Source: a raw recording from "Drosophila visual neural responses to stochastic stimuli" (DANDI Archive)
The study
The authors changed ion channel expression in single neuron types of the fly's motion-detection circuit and asked how the timing of these cells' signals relates to the speed tuning of the direction-selective cells T4 and T5. Mi1 is a medulla neuron that gives excitatory input to T4.

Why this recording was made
It is one of many imaging sessions on manipulated and control flies shown visual stimuli. This living female carries a dominant-negative Shaker potassium channel in Mi1 (Mi1_GC6f_ShDN). Two-photon imaging (930 nm) in the optic lobe; Mi1 neurons express GCaMP6f, brighter when calcium rises. One grey fluorescence panel. The 59.69 s clip is an excerpt (raw frames 3161-3940 of 10105), 4 raw frames averaged per frame, about 0.31 s apart; time 0 is the clip's start, and times assume the stated 13 Hz (the series header says 3 Hz, taken to be an error). Fast changes are blurred. Light smoothing, fixed contrast, 2x enlargement; no bleaching correction. Frames appear already motion-corrected, so black margins or jumps may occur. Stripes or uniform flicker are probably stray stimulus light. The stimulus and its times, scale and orientation are not recorded. The clip was not chosen for its content and may be uneventful.

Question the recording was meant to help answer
How does calcium in Mi1 neurons vary over time during visual stimulation when their Shaker channels are disrupted, compared with control flies?

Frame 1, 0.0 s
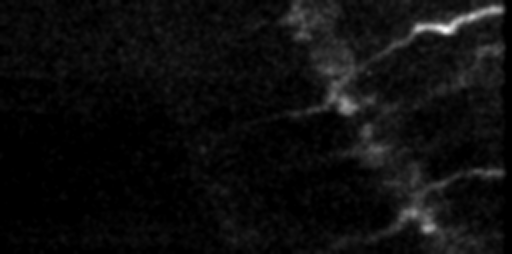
Mi1 neurons are columnar interneurons of the fly's medulla, with roughly one cell per column and so per point in visual space. From other work, each sends one main neurite through the layers, with arbors chiefly in M1, M5 and M9/M10. Light increments relieve glutamatergic inhibition from L1, so Mi1 depolarizes, calcium enters, and its cholinergic output excites T4, which compares signals across neighbouring columns to detect moving bright edges. Shaker normally carries a fast, inactivating potassium current that helps curb and shape depolarization. Dominant-negative subunits should poison the channel tetramers, so calcium responses might become larger or slower, which could shift T4's speed tuning.

Here Mi1 arbors form an oblique row of tufts and bouton-like swellings, probably neighbouring columns cut at one medulla layer. Thin neurites leave two of the tufts on both sides of the row, so these cells continue past this layer; that would fit M5, or M1 with cell-body fibres attached, but the frame cannot decide. GCaMP6f is moderate in the swellings and strongest in one neurite segment. A single frame cannot separate high calcium from more indicator, a thicker process or better focus, so this is only a baseline, with the visual stimulus unknown.

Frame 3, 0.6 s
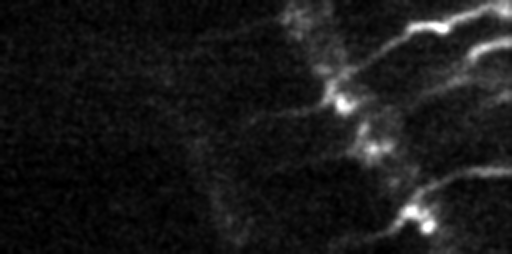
Mi1 arbors in at least three neighbouring columns take up calcium together here, probably because the screen brightens. The background stray light, a likely proxy for overall screen brightness, steps up clearly between 0 and 0.3 s. GCaMP6f in the bouton-like swellings changes only modestly over those first 0.3 s, then reaches two to three times its starting level by 0.6 s, while the tuft at the upper end of the row gains only about a fifth. Such an order fits a brightness increase that relieves L1 inhibition over several columns, with voltage-gated calcium channels opening in the swellings; 0.3 s sampling could still hide a sweep from column to column.

Part of the change may be tissue movement: a neighbouring neurite sharpens already by 0.3 s, before the swellings brighten, as the framing shifts, which suggests a change of plane. A faint second band of arbors also emerges along the neurites' course, probably another Mi1 layer. A later decline with the structures still in focus would support a calcium transient. Without a control, none of this can be assigned to Shaker loss.

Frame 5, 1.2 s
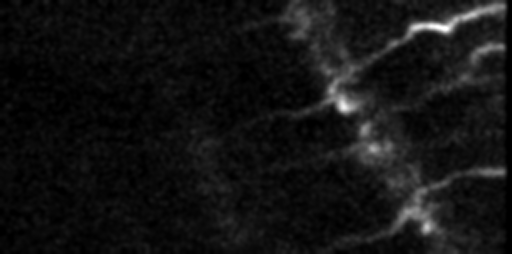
Mi1 arbors in the same three columns are probably clearing calcium after a dimmer moment on the screen. The background stray light has dropped by 0.9 s, and GCaMP6f in the bouton-like swellings is lower by then and lower again by 1.2 s, by over 40% in the lowest column, a third in the middle and a quarter in the upper, while the tuft at the upper end again changes little. As depolarization ends, voltage-gated calcium channels close, and pumps and exchangers remove calcium; a fall over about half a second is plausible given GCaMP6f's own slow decay. If so, remaining potassium currents or returning L1 inhibition still let these cells recover without normal Shaker.

This partly meets the earlier test: the thin neurites crossing the row stay traceable, so general defocus explains the decline poorly. The brightest neurite falls too, by about a fifth, as a whole-cell calcium change would predict. But the neighbouring neurite and the faint second band also fade as the tissue shifts, so a change of plane probably contributes. One rise and fall cannot show whether Shaker loss slowed recovery.

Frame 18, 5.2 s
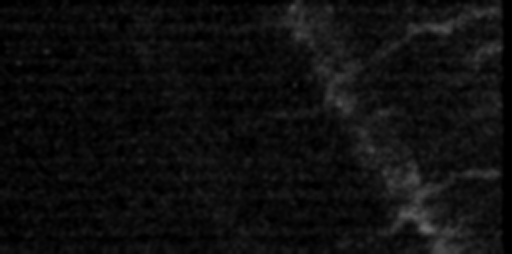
Mi1 columns first diverge, then lose signal together as the screen appears to settle. By 2.5 s the middle column's swellings have faded, while the lowest column brightens in its swelling, arbor and the neurite on both sides, then falls back by 3.1 s; all three partly recover by 3.4 s. Opposite changes in neighbouring columns fit different local input, with graded depolarization admitting calcium throughout one cell; a tilt of the tissue could mimic this.

From 4.0 s, GCaMP6f drops steeply in both main neurites and their swellings, including the brightest neurite, to under half its level of 3.7 s. At the same moment regular faint stripes appear and the background stray light stops fluctuating, while its mean stays the same. A steady screen of similar brightness therefore fits better than darkening: without brightness increments to depolarize them, Mi1 cells stop admitting calcium and pumps clear it. However, the diffuse tufts, notably the upper one, change less, so the sharp processes may have partly left the focal plane. The speed and unevenness argue against bleaching. Shaker's contribution remains untested.

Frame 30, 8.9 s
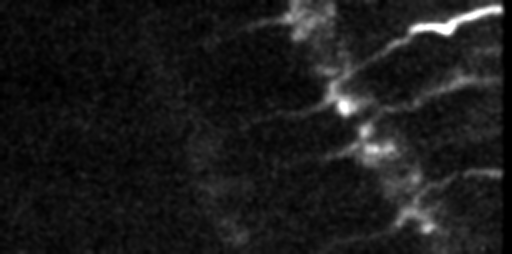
Mi1 neurons stay low in GCaMP6f until about 7.1 s, then probably load with calcium in several columns, in two steps. The brightest neurite and the swelling on its path lead by 7.7 s and the upper tuft follows by 8.0 to 8.3 s, while the stripes of the steady screen are still present; by 8.9 s, as the stripes fade and the background stray light rises, the swellings and neurites of the columns below join steeply. The second step fits renewed brightness increments depolarizing many columns. The first cannot be a response to that change: a local feature invisible in the overall light, spontaneous recovery, or tissue sliding back into focus could produce it.

The main neurites remained faintly traceable along the same paths through the dim phase, so defocus alone does not explain it. Still, extra neurites and the faint second band emerge by 8.9 s, so refocusing may contribute. Signal recovering at least to its earlier level in the upper and middle cells rules out bleaching as the main cause of the dim phase. These cells can still swing widely in signal, but whether Shaker loss enlarges or slows those swings needs controls.

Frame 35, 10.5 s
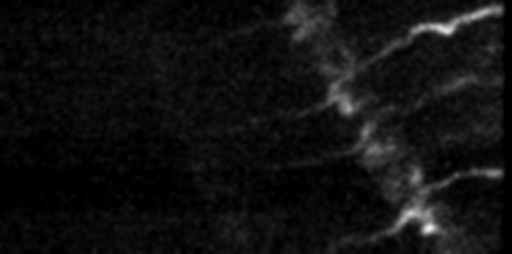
Mi1 columns pass their calcium peak and then part ways. GCaMP6f in the upper and middle columns' swellings peaks at 9.2 s, falls by 9.8 s, holds or recovers slightly at 10.2 s, then drops sharply by 10.5 s, together with their neurites. The lowest column dips after 9.2 s too, but brightens again by 10.2 s in its swelling, arbor and the neurites on both sides, and stays high as its neighbours fade.

Because the lowest cell changes along its whole visible length while neighbours do the opposite, column-specific input is the likelier cause: probably local brightening depolarizes this Mi1 while L1 inhibition returns in the others. The same lowest-column brightening at 2.5 s fits a repeating or passing stimulus, though a recurrent tissue tilt could mimic it, and the faint second band dims again. The neurites keep their paths, which favours calcium clearance over full defocus. Decline starting within about 0.3 s of the peak shows no obvious prolonged plateau, but Shaker's effect on decay needs controls.

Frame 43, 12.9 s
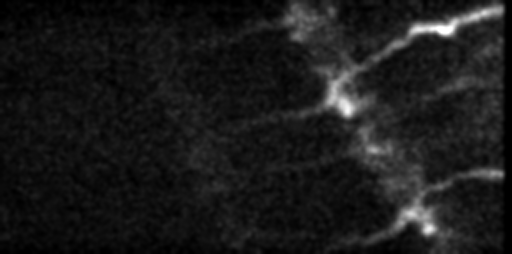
Neighbouring Mi1 cells reverse roles, which strengthens the case for some column-specific input. From 10.8 to 11.7 s, GCaMP6f falls by about half in the lowest column's swelling, arbor and both neurites, in two steps, by 11.1 s and again by 11.7 s, and the middle column dims too. Meanwhile the column with the brightest neurite gains signal in both its swelling and that neurite by 11.4 s and keeps climbing to 12.3 s. The overall stray light hardly changes until 12.0 s, so probably this cell sees local brightening while L1 glutamate hyperpolarizes the others, closing their calcium channels and letting pumps lower calcium.

By 12.6 s the two dim columns rise again alongside their still-bright neighbour, as the stray light climbs, so a brighter screen probably now drives all three. The middle column's fine neurites also vanish and reappear, then blur by 12.9 s while its swelling stays bright, so small focus shifts probably exaggerate its swings.

The bright column stays elevated for at least 1.5 s, but sustained light could do this as easily as lost Shaker repolarization; without stimulus times and controls, the two cannot be separated.

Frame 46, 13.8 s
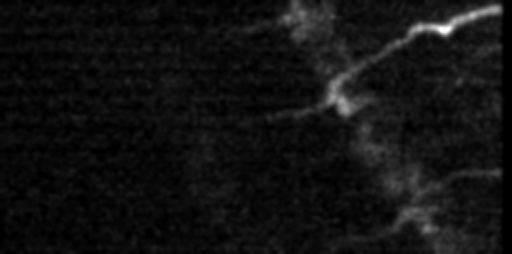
Mi1 neurons in the three clearest columns probably stop taking in calcium together, ending the overlap in their activity. GCaMP6f holds or rises slightly in their swellings until 13.2 s, then falls by 13.5 s and further by 13.8 s, to about 40% in the middle and lowest cells and 60% in the upper. The lowest cell fades in its swelling, arbor and both neurites, and the middle swelling nearly merges with its diffuse arbor. The regular stripes that marked the first low phase return over the same frames, so the screen is probably settling to steady light again; with no further brightness increments, calcium channels close while pumps clear calcium. The upper cell's elevation therefore ends after roughly two seconds, so it is not locked in a plateau.

That cell's bright neurite dims somewhat less than its swelling, perhaps because its thicker process clears calcium more slowly or because display saturation hides part of the fall. Diffuse tufts also change less, and one emerges beside the lowest swelling, so a focus shift may contribute. A decline over about 0.6 s is compatible with GCaMP6f decay, so it gives no clear sign of slowed recovery with Shaker disrupted.

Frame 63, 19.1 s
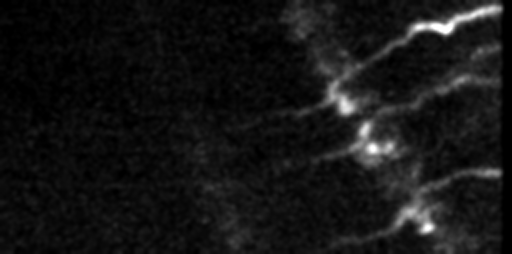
Mi1 neurons go through a second shared low phase, then probably reload with calcium. By 14.8 s GCaMP6f has collapsed in all three columns, including the brightest neurite, whose fall had lagged; slower clearance in a thicker process or display saturation could explain that lag. The signal stays low through 16.6 s, apart from a small upper-cell bump at 15.1 s, while regular stripes and an even background indicate a steady screen no dimmer than before. Loss of brightness increments, rather than darkness, would explain quiet Mi1 cells. A weak rise in the upper swelling and the faint neurites by 17.2 s does not last. By 18.2 s the middle column's swellings and neurite lead among the columns' arbors, and by 19.1 s, once the stripes have gone, the upper and lowest swellings join.

At the 8.9 s recovery the upper column led instead, so the order is not fixed. The middle cell's lead begins before the stripes end, so it is not a response to that change. The upper-end tuft stays dimmer than at 13.8 s, arguing against uniform refocusing, although the re-emerging second band suggests some focus change. Stripes ending near 8.6 and 18.8 s point to a repeating stimulus of about 10 s; Shaker's role still needs controls.

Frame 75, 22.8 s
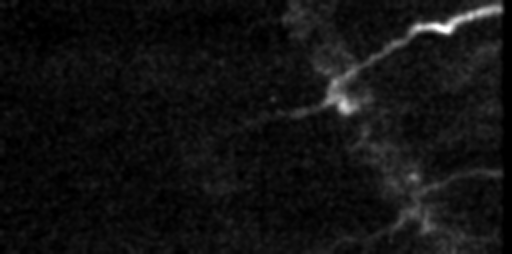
Mi1 columns leave their shared high phase one at a time. All three swellings peak near 19.4 s. The middle cell, which led the last rise, then falls fastest: its GCaMP6f drops by about a third by 20.0 s while the upper and lowest swellings lose little and the lowest arbor is still brightening, and it continues down through 20.9 s in its swellings and the neurites on both sides. A local bright feature leaving its column earliest would fit, with returning L1 inhibition closing calcium channels. The middle swellings also blur into diffuse arbor, so slight defocus may exaggerate the loss.

All three columns dip at 20.9 s, just after a brief fall in the stray light, so a dimmer moment on the screen may contribute; the brightest neurite also softens as the framing shifts, and the upper swelling rebounds by 21.5 s, so the dip is probably partly movement. The lowest cell fluctuates at an intermediate level until 22.2 s, then fades steeply along its whole visible length by 22.8 s. The upper swelling falls less, and its thick neurite stays bright, as before. Mi1 decay here therefore varies between cells sharing the same manipulation, so one decay cannot measure the effect of Shaker loss.

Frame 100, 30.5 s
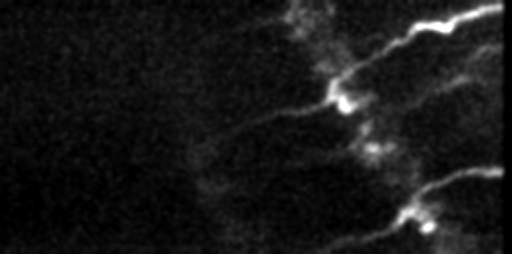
Mi1 neurons complete a third shared low phase and then probably reload with calcium. By 24.0 s GCaMP6f has collapsed in all three columns and the brightest neurite, which had stayed high until the stripes returned at 23.7 s; the lows come around 24.5 to 26.5 s. Recovery starts gradually: the lowest column's neurite and a piece of its neighbour's reappear by 26.5 s, and the middle swellings and upper-end tuft strengthen by 28.0 s. The upper cell then surges by 29.2 s. At 29.5 s all three columns, their neurites and the tuft dip sharply, together with the stray light, and rebound by 29.8 s, which fits a brief dimming of the screen followed by Mi1 across the columns. All are still climbing at 30.5 s, the lowest cell most strongly.

Recoveries near 8, 18 and 28 s, with stripes marking each low phase and fading as it ends, make a repeating stimulus of about 10 s likely. Since mean stray light does not fall in the low phases, a steady grey screen, with Mi1 adapted, fits better than darkness, although the returning second band still allows some refocusing. Repeated full recovery shows robust responsiveness despite disrupted Shaker, but not Shaker's effect.

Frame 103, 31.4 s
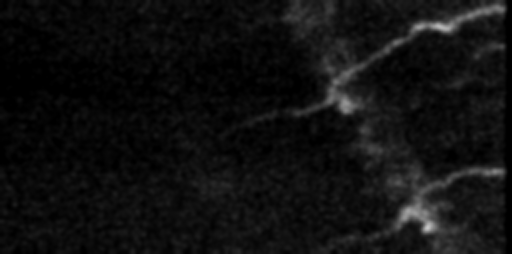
Mi1 cells in all three columns cross a shared calcium peak and probably start clearing it together. GCaMP6f rises further by 30.8 s, slightly in the upper and lowest swellings and by about a third in the middle swellings and the lowest arbor. By 31.1 s all three columns have dropped by a third or more, and by 31.4 s the middle swellings have almost merged into diffuse arbor, while the lowest swelling holds.

Such synchrony, unlike the staggered exit at 22.8 s, fits one change across these columns that reduces depolarization and closes calcium channels. The stray light falls sharply between 30.8 and 31.1 s and stays low, so a dimmer screen is the likely cause. The brightest neurite now falls promptly with its swelling, which weakens slower clearance in a thicker process as a fixed explanation for its earlier lag. It stays sharply traceable, so gross defocus is unlikely, though the blurring middle arbor and fading second band suggest some movement.

The fall within about 0.6 s again gives no clear sign of prolonged calcium, but Shaker's effect needs controls.

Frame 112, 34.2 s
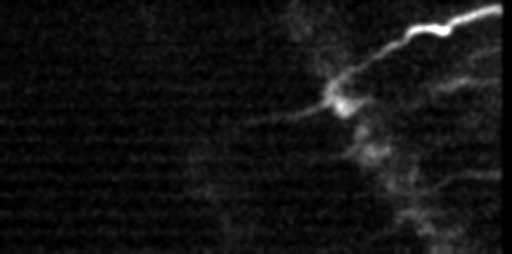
Neighbouring Mi1 cells diverge after their shared decline, so input is not identical across columns. The lowest cell loses more GCaMP6f signal in its swelling and both neurites by 32.0 s and, after a small partial rise near 32.5 s, sinks further, as returning L1 inhibition would predict. The upper cell instead peaks at 32.6 s, during a brighter moment in the stray light, falls to a low at 33.2 to 33.5 s while that light is dim, and nearly doubles by 33.8 s, in its swelling and its thick neurite. Two rises about 1.2 s apart suggest fluctuating depolarization, with calcium partly cleared between them despite disrupted Shaker.

The middle swellings stay low until 33.5 s, then brighten by 33.8 s; a neighbouring neurite also emerges, so a focus shift may contribute. The upper neurite is traceable throughout, so focus loss alone explains its swings poorly.

Regular stripes return at 33.8 s, on the usual 10 s schedule, as the stray light steps from dim to its steady middle level. That step is itself a brightening, so it could briefly drive these ON cells before a steady screen quiets them, though the lowest cell hardly responds.

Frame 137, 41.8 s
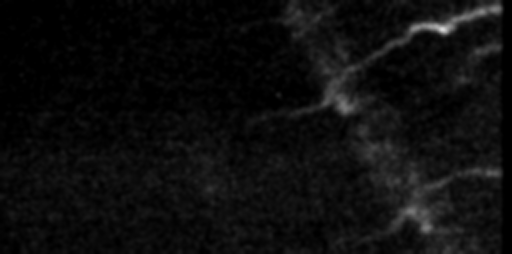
Mi1 neurons pass through a fourth shared low phase and then probably reload with calcium, close to when the proposed 10 s cycle predicts. The upper cell loses GCaMP6f first: its swelling and thick neurite collapse by 35.4 s while the middle swellings hold, and all three columns are low by 36.6 s. The upper-end tuft, however, starts rising at 36.3 s and strengthens several-fold by 37.2 s, with its inner neurite emerging, ahead of the other columns. By 38.2 s the upper and lowest cells have recovered strongly, and the middle swellings catch up by 38.8 to 39.1 s. Regular stripes persist until about 38.5 s, so these first rises occur under a still steady screen; local input, a slow rebound, or tissue moving into focus could cause them, and the framing shifts here too.

The high phase is then uneven: after 40.3 s the lowest and middle cells both fade by about a third by 40.6 s while the upper holds more. The lowest dips by 40.9 s, recovers by 41.5 s and slips back by 41.8 s, as the middle swellings blur away and the upper cell dims. Returning L1 inhibition in individual columns would fit, with some defocus in the middle one. Repeated clearance still rules out a locked plateau, but Shaker's effect on kinetics needs controls.

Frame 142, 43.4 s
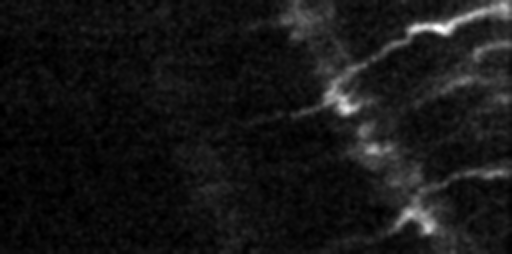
Mi1 cells in all three columns rise, fall and rise again within 1.6 s, so input common to the columns now outweighs column-specific input. GCaMP6f climbs to a first peak at 42.5 s, with the upper swelling strongest, drops abruptly by 42.8 s, is still low or only starting to recover at 43.1 s and rebounds steeply by 43.4 s. The stray light takes a matching course, brighter at 42.2 to 42.5 s, dim at 42.8 s and bright again from 43.1 s, with the cells' rebound following within about 0.3 s. A fluctuating screen that repeatedly relieves and restores L1 inhibition is therefore the likeliest cause, with calcium partly cleared between peaks.

Movement still contributes: the framing shifts between 43.1 and 43.4 s, and the middle swellings, blurred at 41.8 s, sharpen into separate spots at 43.4 s. The upper-end tuft and the neighbouring neurites change with the columns, which either cause predicts. The 0.3 s drop is therefore a poor measure of calcium clearance. The upper and lowest neurites stay traceable throughout, which supports a calcium change, but Shaker's effect remains unresolved.

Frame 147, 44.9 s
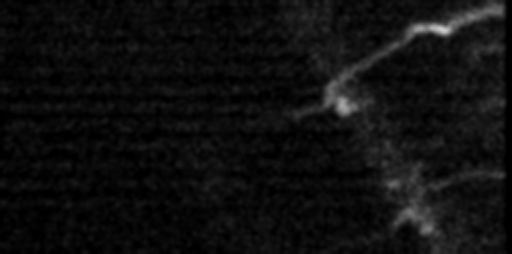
Mi1 columns leave their brief shared peak separately, so column-specific behaviour again becomes plausible. The middle cell loses GCaMP6f signal first: its swellings and the neurite leading toward them fade through 43.7 and 44.0 s, and by 44.6 s only diffuse arbor remains. The upper cell dips at 43.7 s, but its swelling recovers by 44.0 s and stays high to 44.6 s. The lowest cell drops to an intermediate level and holds it. Regular stripes return at 43.7 s and stay, with the background light even, so the screen has probably turned steady; the cells then differ in how quickly they quieten, either through their last local input or through their own adaptation and clearance.

Another neighbouring neurite and the upper-end tuft fade with the middle cell, however, so a slight tilt may contribute, although the upper neurite stays sharp.

By 44.9 s the upper and lowest cells dim together while still in view, starting the decline expected in a steady epoch. The upper cell has kept its signal for about a second into that epoch; this cannot be assigned to disrupted Shaker without controls.

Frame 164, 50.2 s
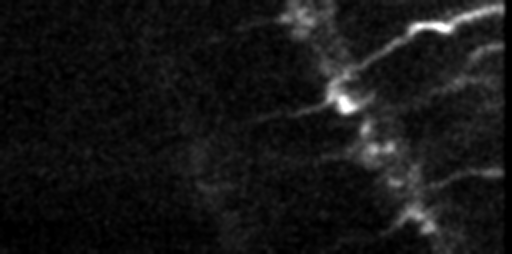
Mi1 neurons complete a fifth shared low phase and then probably reload with calcium, with the middle cell leading. The upper cell's swelling and thick neurite lose most of their GCaMP6f signal by 45.2 s and drift lower to about 47.4 s, and the lowest cell fades along its length, as clearance after reduced drive would predict. The middle neurite and swellings begin to emerge by 47.4 s and are bright by 48.0 s. The upper swelling follows by 48.3 s, and the lowest swelling and neurites strengthen by 49.2 s.

The stripes of the steady screen end near 48.6 s, again matching the proposed 10 s cycle. The middle cell therefore leads that change by about a second, which local input, spontaneous recovery or refocusing could explain, while the lowest cell follows it. At 49.8 s the middle cell dips to about half its peak and by 50.2 s has partly returned, while the upper cell surges. Only one column dips, which fits local input better than uniform refocusing, although the upper neurite's distortion at 47.4 s and the returning second band show that movement contributes.

Responsiveness persists, but Shaker's effect needs controls.

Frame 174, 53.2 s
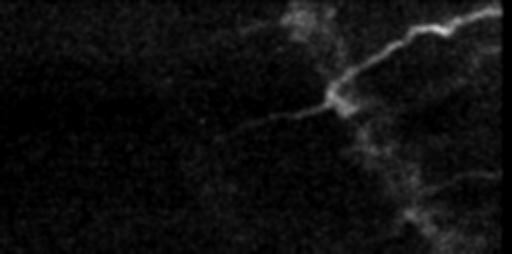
Mi1 cells in all three columns probably follow a shared, fluctuating drive. GCaMP6f is high at 51.1 s, roughly halves in the upper and lowest cells by 51.7 s, dropping in every swelling and neurite, rebounds by 52.3 s, holds to 52.6 s, then falls again by 53.2 s. The background stray light dims toward 51.7 s, swings through bright moments at 52.0 and 52.6 s and dims by 53.2 s, so brightness changes of the screen are the likely cause. At 51.7 s the arbors keep their shapes and positions as they dim together, which fits reduced depolarization and calcium clearance, with renewed entry afterwards, better than sideways movement. However, the upper-end tuft and neighbouring neurites dim too, so a small shift in depth remains possible.

The 53.2 s fall is less uniform: the middle swellings nearly vanish and the lowest cell fades, while the upper cell's inner neurite stays traceable further and the framing shifts, so movement probably deepens it.

Clearance and reloading about 1.5 s apart argue against prolonged calcium here, but Shaker's effect needs controls.

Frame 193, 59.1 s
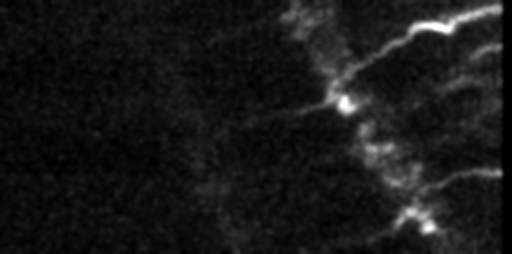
Mi1 neurons complete a sixth shared low phase and then probably reload with calcium, after a false start. GCaMP6f rises briefly in the upper and lowest cells at 53.8 s, then collapses by 54.5 s as regular stripes mark a steady screen. The upper cell partly recovers by 55.7 s and sinks to a minimum near 57.2 s, so its decline is not smooth. The middle swellings emerge by 56.0 s, with their neurite by 57.2 s, while the upper cell is still dim. At 57.5 to 57.8 s the middle and upper cells rise together, but both fall back by 58.2 to 58.5 s. Between 58.5 and 59.1 s, as the stripes end and the stray light brightens, the upper and lowest cells surge, and the middle one follows, fitting renewed depolarization and calcium entry.

Recoveries near 8, 18, 28, 38, 48 and 58 s give five intervals of about 10 s, matching the alternation of steady and fluctuating stray light, so stimulus epochs are the likeliest cause. Framing shifts and the returning second band mean refocusing contributes, especially to the middle cell's early emergence.

Strong responses at the clip's end argue against appreciable bleaching, but any effect of Shaker on their size or timing needs stimulus times and controls.

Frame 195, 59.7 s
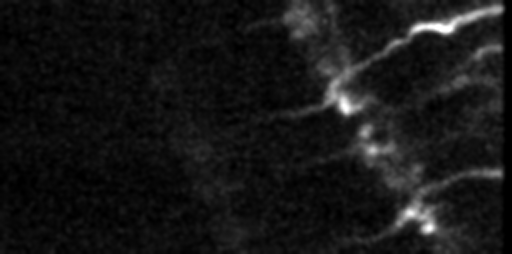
Mi1 neurons stay in their high-calcium phase as the clip ends. At 59.4 s GCaMP6f dips by about a sixth in the upper swelling and a third in the lowest, then mostly returns by 59.7 s, when the lowest arbor reaches its highest level of this recovery. The background stray light is unchanged at the dip, so a dimmer screen does not explain it; a change that brief is probably partly a small shift in depth or position, with continued drive keeping calcium entry ahead of clearance.

Other signs also point to such a shift. The middle swellings tighten into separate spots and a thin neurite emerges on their inner side, as one does beside the upper-end tuft, while the diffuse arbor between the middle and lowest cells fades. Inner neurites in more columns support the reading that these Mi1 cells continue past this layer.

The cells have repeatedly loaded and cleared calcium with Shaker disrupted, but whether response size or timing differs from normal needs control flies and stimulus times.

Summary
Mi1 neurons relay light increments to T4: less glutamatergic inhibition from L1 depolarizes them [PMC6845231], calcium enters and cholinergic output follows [PMC5435463]. GCaMP6f here reports calcium in swellings and neurites of three clear columns at one medulla layer, with a fainter second layer.

Stray light in the background gives a partial record of the screen. It alternates every 10 s between about 5 s of fluctuating brightness and about 5 s of steady light of the same mean, marked by regular stripes (steady from about 4, 14, 24, 34, 44 and 54 s). Mi1 signal averages about half as much in the steady epochs, giving six shared low phases with recoveries near 8, 18, 28, 38, 48 and 58 s. Within fluctuating epochs the columns tend to follow the overall brightness within about 0.3 s, as in the rise at 0.6 s and the shared dips at 29.5, 42.8 and 51.7 s.

Missing brightness increments, rather than darkness, probably explain the low phases. Columns still diverged: the lowest cell stayed bright at 10.5 s as its neighbours faded, then dimmed by 11.7 s while the upper cell brightened. Some rises began up to a second or more before the steady light ended, so local input, spontaneous recovery or movement in depth also contributed. Signal remained strong at 59.7 s, so bleaching was minor.

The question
The movie answers this partly. With Shaker disrupted, Mi1 calcium still follows brightness fluctuations, rises and falls about 1 to 1.5 s apart (32.6 to 33.8 s; 51.1 to 52.6 s), and falls within about 0.6 s (31.4 s), so there is no obligatory long plateau.

Two control clips from other flies show the same 10 s alternation of stray light. In one, Mi1 signal tracks the light as closely and with the same lag, within one 0.3 s frame; in the other no tracking could be detected. No difference from control can therefore be claimed. Nor is the low steady phase a fixed signature: a later clip of this fly shows no drop in mean signal during steady light, and one control is higher then. Stimulus content is unknown, frames are 0.3 s apart, and focus shifts affect amplitude and kinetics.

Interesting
1. The middle cell led recovery near 18, 48 and 57 s and the upper cell or the tuft near 8 and 37 s, often before the steady light ended. This could reflect local features on the screen, adaptation wearing off, or refocusing. Confidence is low. Mapping each column's receptive field, aligning traces to the stimulus and adding a calcium-independent marker would test it.

2. Swelling, arbor and neurites on both sides usually changed together, as in the lowest cell at 10.5 s, suggesting that depolarization and calcium entry extend along Mi1. The upper neurite's smaller fall at 13.8 s hints at compartment differences, but saturation hides part of it. Confidence is moderate for the shared change and low for the lag. Faster imaging with a voltage indicator would help.

3. The second band tended to reappear during recoveries. It may be another Mi1 layer active in phase, or tissue moving into focus. The later clip of the same fly shows rounded profiles beyond a similar band that could be cell bodies; if so, that band is M1 and the bright row M5. Confidence is low. Rapid volumetric imaging with a structural reference dye would separate these.

